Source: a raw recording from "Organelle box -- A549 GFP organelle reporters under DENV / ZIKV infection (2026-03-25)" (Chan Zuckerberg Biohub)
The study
Live A549 human lung adenocarcinoma cells, each well carrying one GFP-tagged marker (NPM1, H2BC21, ACTB, SLC3A2 or G3BP1), were imaged in 3D every 6 h on a spinning-disk confocal, in dengue-infected, Zika-infected and two uninfected wells. The collection allows a marker to be compared across these conditions.

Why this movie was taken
It is one of nine G3BP1 fields from the dengue well (C5); nobody chose it for what it shows. Left: GFP-G3BP1 (a marker for stress granules), a maximum projection that may not span the full cell depth, shown with gamma 0.7 and fixed contrast; the brightest parts can saturate. Right: label-free phase, one plane, reconstructed from brightfield. Four frames, at 0, 6, 12 and 18 h after the first; filming began a few hours after virus was added, and neither the exact delay nor the dose is given. Scale 0.353 µm per pixel. No channel reports which cells are infected. Cells can move, divide or detach unseen between frames; bleaching, drift and focus are uncorrected. Fields of one well may overlap and are not independent replicates.

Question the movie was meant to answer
Does the distribution or brightness of G3BP1, or the appearance of the cells, change over 18 h in a dengue-infected well, and if so in which cells and when?

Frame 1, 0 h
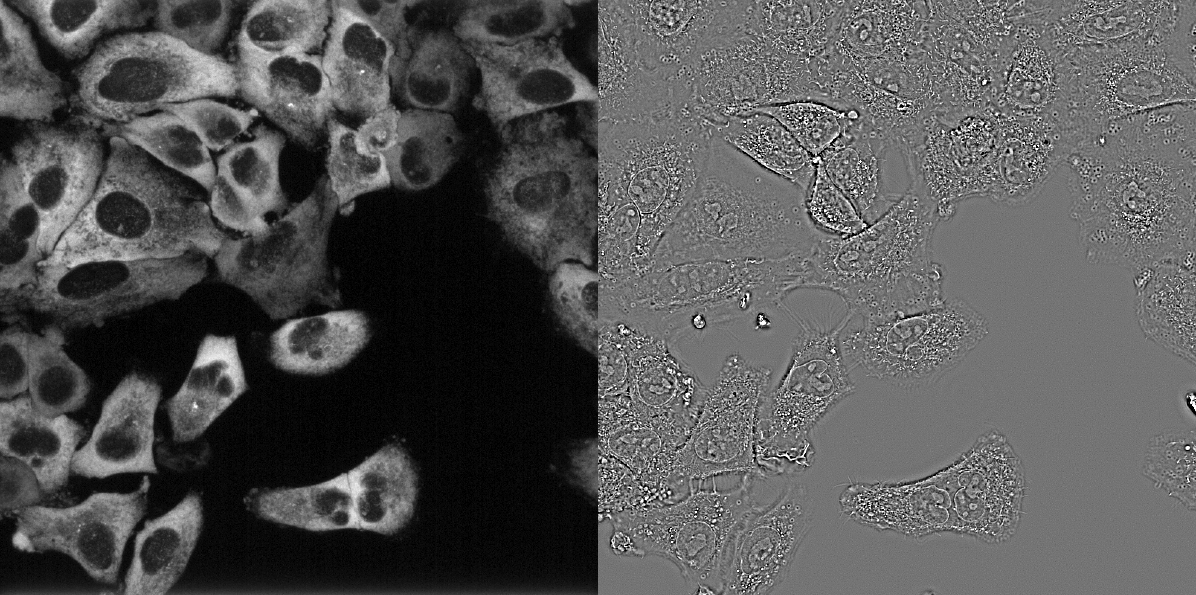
These A549 cells are a lung-derived epithelial line growing as a patchy monolayer, each carrying GFP on G3BP1, an RNA-binding protein of the cytosol. In unstressed cells G3BP1 stays dispersed. When translation initiation stalls, for example after eIF2α phosphorylation, mRNAs released from ribosomes bind G3BP1 and condense with it into stress granules. Dengue replicates its RNA on remodelled ER membranes, and its double-stranded intermediates can activate PKR; in other A549 work, PKR-dependent eIF2α phosphorylation appeared only after 12 h of dengue infection and peaked at 24 h (PMC10653888). Yet dengue-infected Huh7 cells formed no stress granules and resisted arsenite-induced ones (PMC5225315), so an infected cell need not show granules. Dengue's subgenomic RNA also binds G3BP1, but the effect shown there was blocked translation of interferon-stimulated mRNAs (PMC4081823).

At this point nearly all cells look unstressed by this measure: G3BP1 fills the cytoplasm smoothly and is largely excluded from nuclei. A few cells hold isolated bright spots, including a small cluster beside the nucleus of one cell at the gap; uninfected fields show the same spots, so they are probably a baseline feature of this line. G3BP1 level differs between neighbours, probably reflecting expression and cell thickness. Several nuclei are lobed or indented, as in uninfected cells, and a closely joined pair may be recent daughters. Phase shows mostly spread cells with distinct nucleoli, plus a few compact, high-contrast cells that may be thicker or partly retracted. None of this identifies infected cells.

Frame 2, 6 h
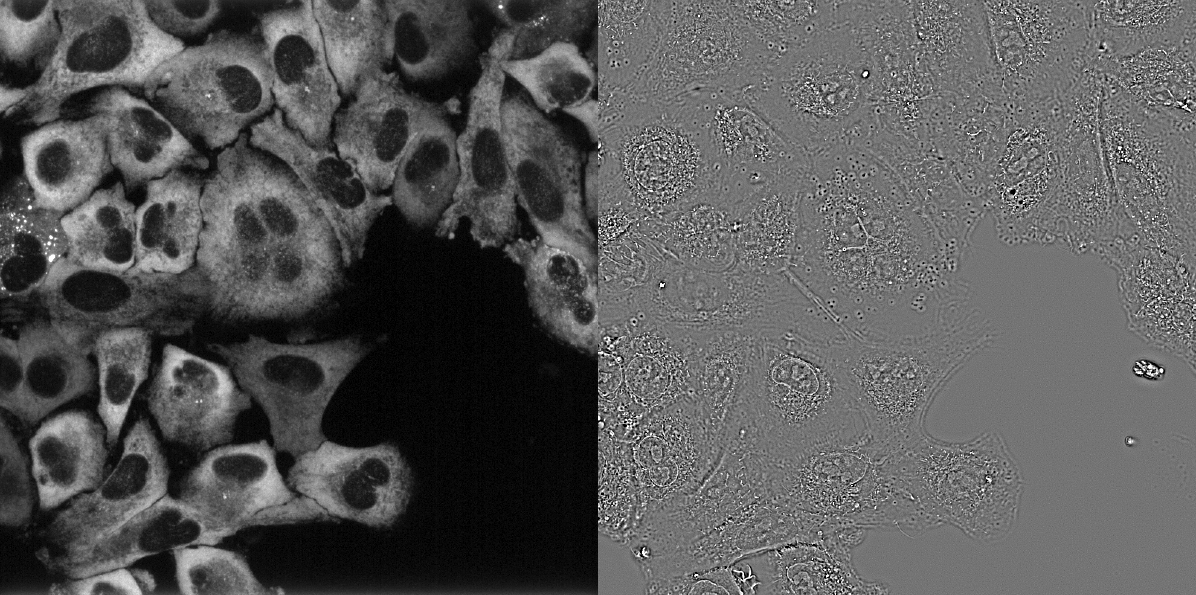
G3BP1 has now condensed in a small minority of cells. A cell at the left edge holds many bright cytoplasmic spots of varied size, and its cytoplasm between them is dimmer than in most neighbours, as expected if G3BP1 leaves the dispersed pool for stress granules. Part of another cell at the upper right edge also contains several spots, and a third, at the right edge beside the gap, carries finer puncta crowded around its lobed nucleus. Infection with PKR activation could cause this, and uninfected fields at the same time hold no granule-filled cell; but other stress is possible, and the rarity fits either few infected cells or viral suppression of granules. I cannot trace the left-edge cell back to 0 h, so its granules may have formed here or arrived with it.

Most cells keep smooth, cytoplasmic G3BP1. A few have one or two spots beside the nucleus, including a probable survivor from 0 h with a lobed nucleus. Uninfected cells carry such spots too, which suggests persistent aggregates rather than a new stress response.

The epithelium has rearranged, with cells spreading into former spaces. A broad cell with about four nuclear profiles is probably multinucleate or has a deeply lobed nucleus; its origin is unseen.

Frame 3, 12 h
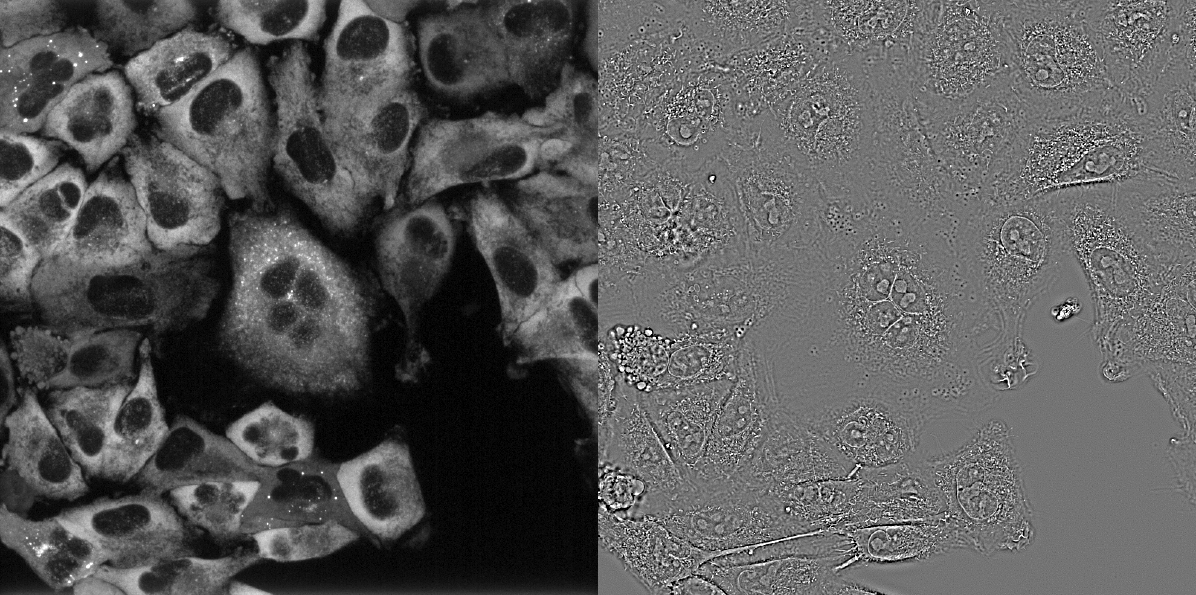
G3BP1 condensation is now more widespread, though still in a minority of cells, and it takes two forms. Several cells along the left side and lower margin, and one at the upper right, hold discrete spots. In the lower-margin cell, round granules stand out in a dim cytoplasm around a deeply lobed nucleus, fitting recruitment from the dispersed pool into stress granules. In another, near the top left, G3BP1 instead gathers in irregular patches pressed against the nucleus and along a cleft across it. I cannot trace these cells back individually, so migration may contribute to the rise.

The broad cell, which I can follow, is indeed multinucleate: phase separates four nuclei. Its cytoplasm has gained many fine puncta and a brighter cluster between the nuclei, while its signal between them has fallen by about 10–25% since 6 h. Both suggest new small condensates drawing on the dispersed pool, though focus, bleaching or cell thickness could contribute. They could be early stress granules after PKR activation. In A549 cells, RNase L activation by double-stranded RNA also produces small G3BP1 bodies distinct from stress granules (PMC7008361). Stress linked to the cell's abnormal state is possible too.

Two compact cells have strongly lobed nuclei around a central G3BP1-containing region, but uninfected cells have such nuclei as well, so they say little about infection. At the left edge, a cell covered in blebs is probably dying, yet its G3BP1 shows no large granules. Most cells remain smooth.

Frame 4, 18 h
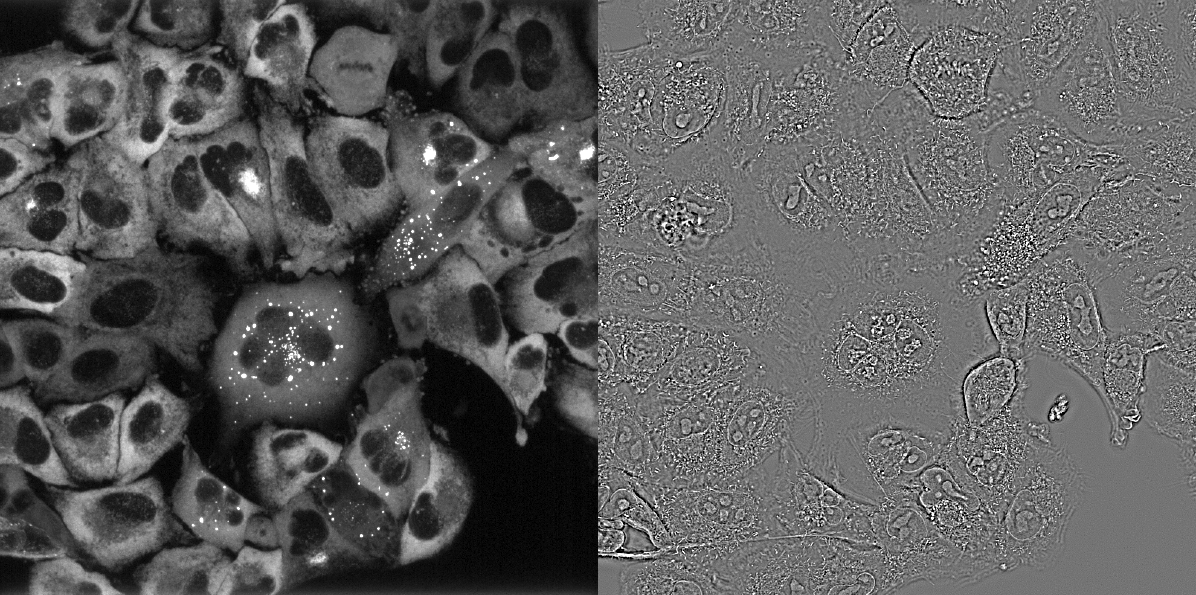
G3BP1 condensation has advanced sharply, most convincingly in the tetranucleate cell. Its fine puncta have given way to bright, round granules, densest between the four nuclei. Since the same cell changed, migration cannot explain this, and the earlier puncta now look like real precursors. In its central region the share of G3BP1 signal in condensates has risen from about 7% to at least 22%, a minimum because the granules saturate. The cytoplasm between them is smoother but hardly dimmer than at 12 h, so the granules probably grew largely by collecting the fine puncta, through fusion or exchange that this spacing hides.

Granules also fill an elongated cell at the upper right and cells at the lower margin. Several others instead hold one dense mass beside an indented or lobed nucleus, perhaps clustered granules or G3BP1 gathered near remodelled ER; its brightness hides internal structure. One cell at the upper right has both a mass and a few separate granules, so the two forms can coexist.

Stress remains uneven: most cells stay smooth, and one at the top is in metaphase, its chromosome plate excluding dispersed G3BP1. Uninfected fields at this time stay almost free of granules, apart from one cell with a dense cluster, whereas another dengue field and a Zika field show both forms. That favours virus exposure as the cause, and the late rise suits PKR or RNase L activation by viral RNA. No marker shows that the granular cells are the infected ones.

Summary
G3BP1 is a cytosolic RNA-binding protein. When translation initiation stalls, it condenses with released mRNAs into stress granules. In these A549 cells it began (0 h) almost entirely dispersed through the cytoplasm, with isolated spots in a few cells like those in uninfected fields. By 6 h, a left-edge cell held many granules and two cells at the right edge held fewer or finer ones. By 12 h, several cells did, one had irregular patches against its nucleus, and a large tetranucleate cell had gained fine puncta. By 18 h, that cell held bright, round granules in a smoother cytoplasm, probably through growth and fusion of the smaller condensates. Granules also filled an elongated neighbour and some lower-margin cells, while others held a single dense perinuclear mass. Most cells stayed smooth throughout, and one was in metaphase at 18 h. Meanwhile, the epithelium spread into its gap, covering about 49% of the field at first and 69% at the end, and one cell blebbed at 12 h without large granules. Uninfected fields stayed almost free of granules, so virus exposure is the likely driver. Dengue can trigger PKR but can also suppress granules, so granules alone neither prove nor exclude infection of a given cell.

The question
Largely answered for the well, not for individual infected cells. G3BP1 distribution changes in a minority of cells: rarely at 6 h, in more at 12 h and most strongly at 18 h. The tetranucleate cell is the best evidence within the movie, because it can be followed from smooth at 6 h through puncta at 12 h to granules at 18 h. Most other granular cells cannot be traced, so migration may affect the local rise. However, counts of bright spots, by one detector, go 6, 35, 35 and 119 here. They reach 53 in another dengue field and 223 in a Zika field at 18 h, but only 6, 12 and 29 in three fields from two uninfected wells; one uninfected cell does carry a dense cluster. With one dengue well, a well effect cannot be excluded, though the Zika well points the same way. The timing suits A549 cells in other work, where PKR-dependent eIF2α phosphorylation rises after 12 h of dengue infection and peaks at 24 h (PMC10653888). Overall brightness does not change: median cell signal stays within about 4% of its starting value. Granular cells often have dimmer cytoplasm; in the tetranucleate cell this dimming came mainly between 6 and 12 h. Cell shape changes mainly with spreading.

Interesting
1. Granules differ in form at 18 h: some cells hold scattered round granules, others one dense mass beside an indented nucleus, and one holds both. The difference recurs in the second dengue field and the Zika field. The masses could be clustered granules, aggregates or G3BP1 near viral replication membranes, which gather beside the nucleus in Zika and dengue infection (PMC10754076). Small granules could also be RNase L-dependent bodies, which A549 cells form in response to double-stranded RNA (PMC7008361); dengue often activates RNase L in these cells (PMC8177694). Staining for dsRNA and NS3, in wild-type, PKR-deficient and RNase L-deficient cells, would separate these.

2. Indented or lobed nuclei surround perinuclear cytoplasm in several cells, but they were present at 0 h and are common in the uninfected fields, so they are probably a trait of this line rather than a viral effect. Scoring nuclear shape against viral antigen would show whether infection adds to it.

3. The tetranucleate cell shows the clearest granule growth. Failed cytokinesis or fusion could have produced it, but multinucleation is not required, since an elongated cell with one nucleus is just as granular. Imaging G3BP1 every few minutes with a viral reporter would show whether granules fuse and whether infection precedes them.

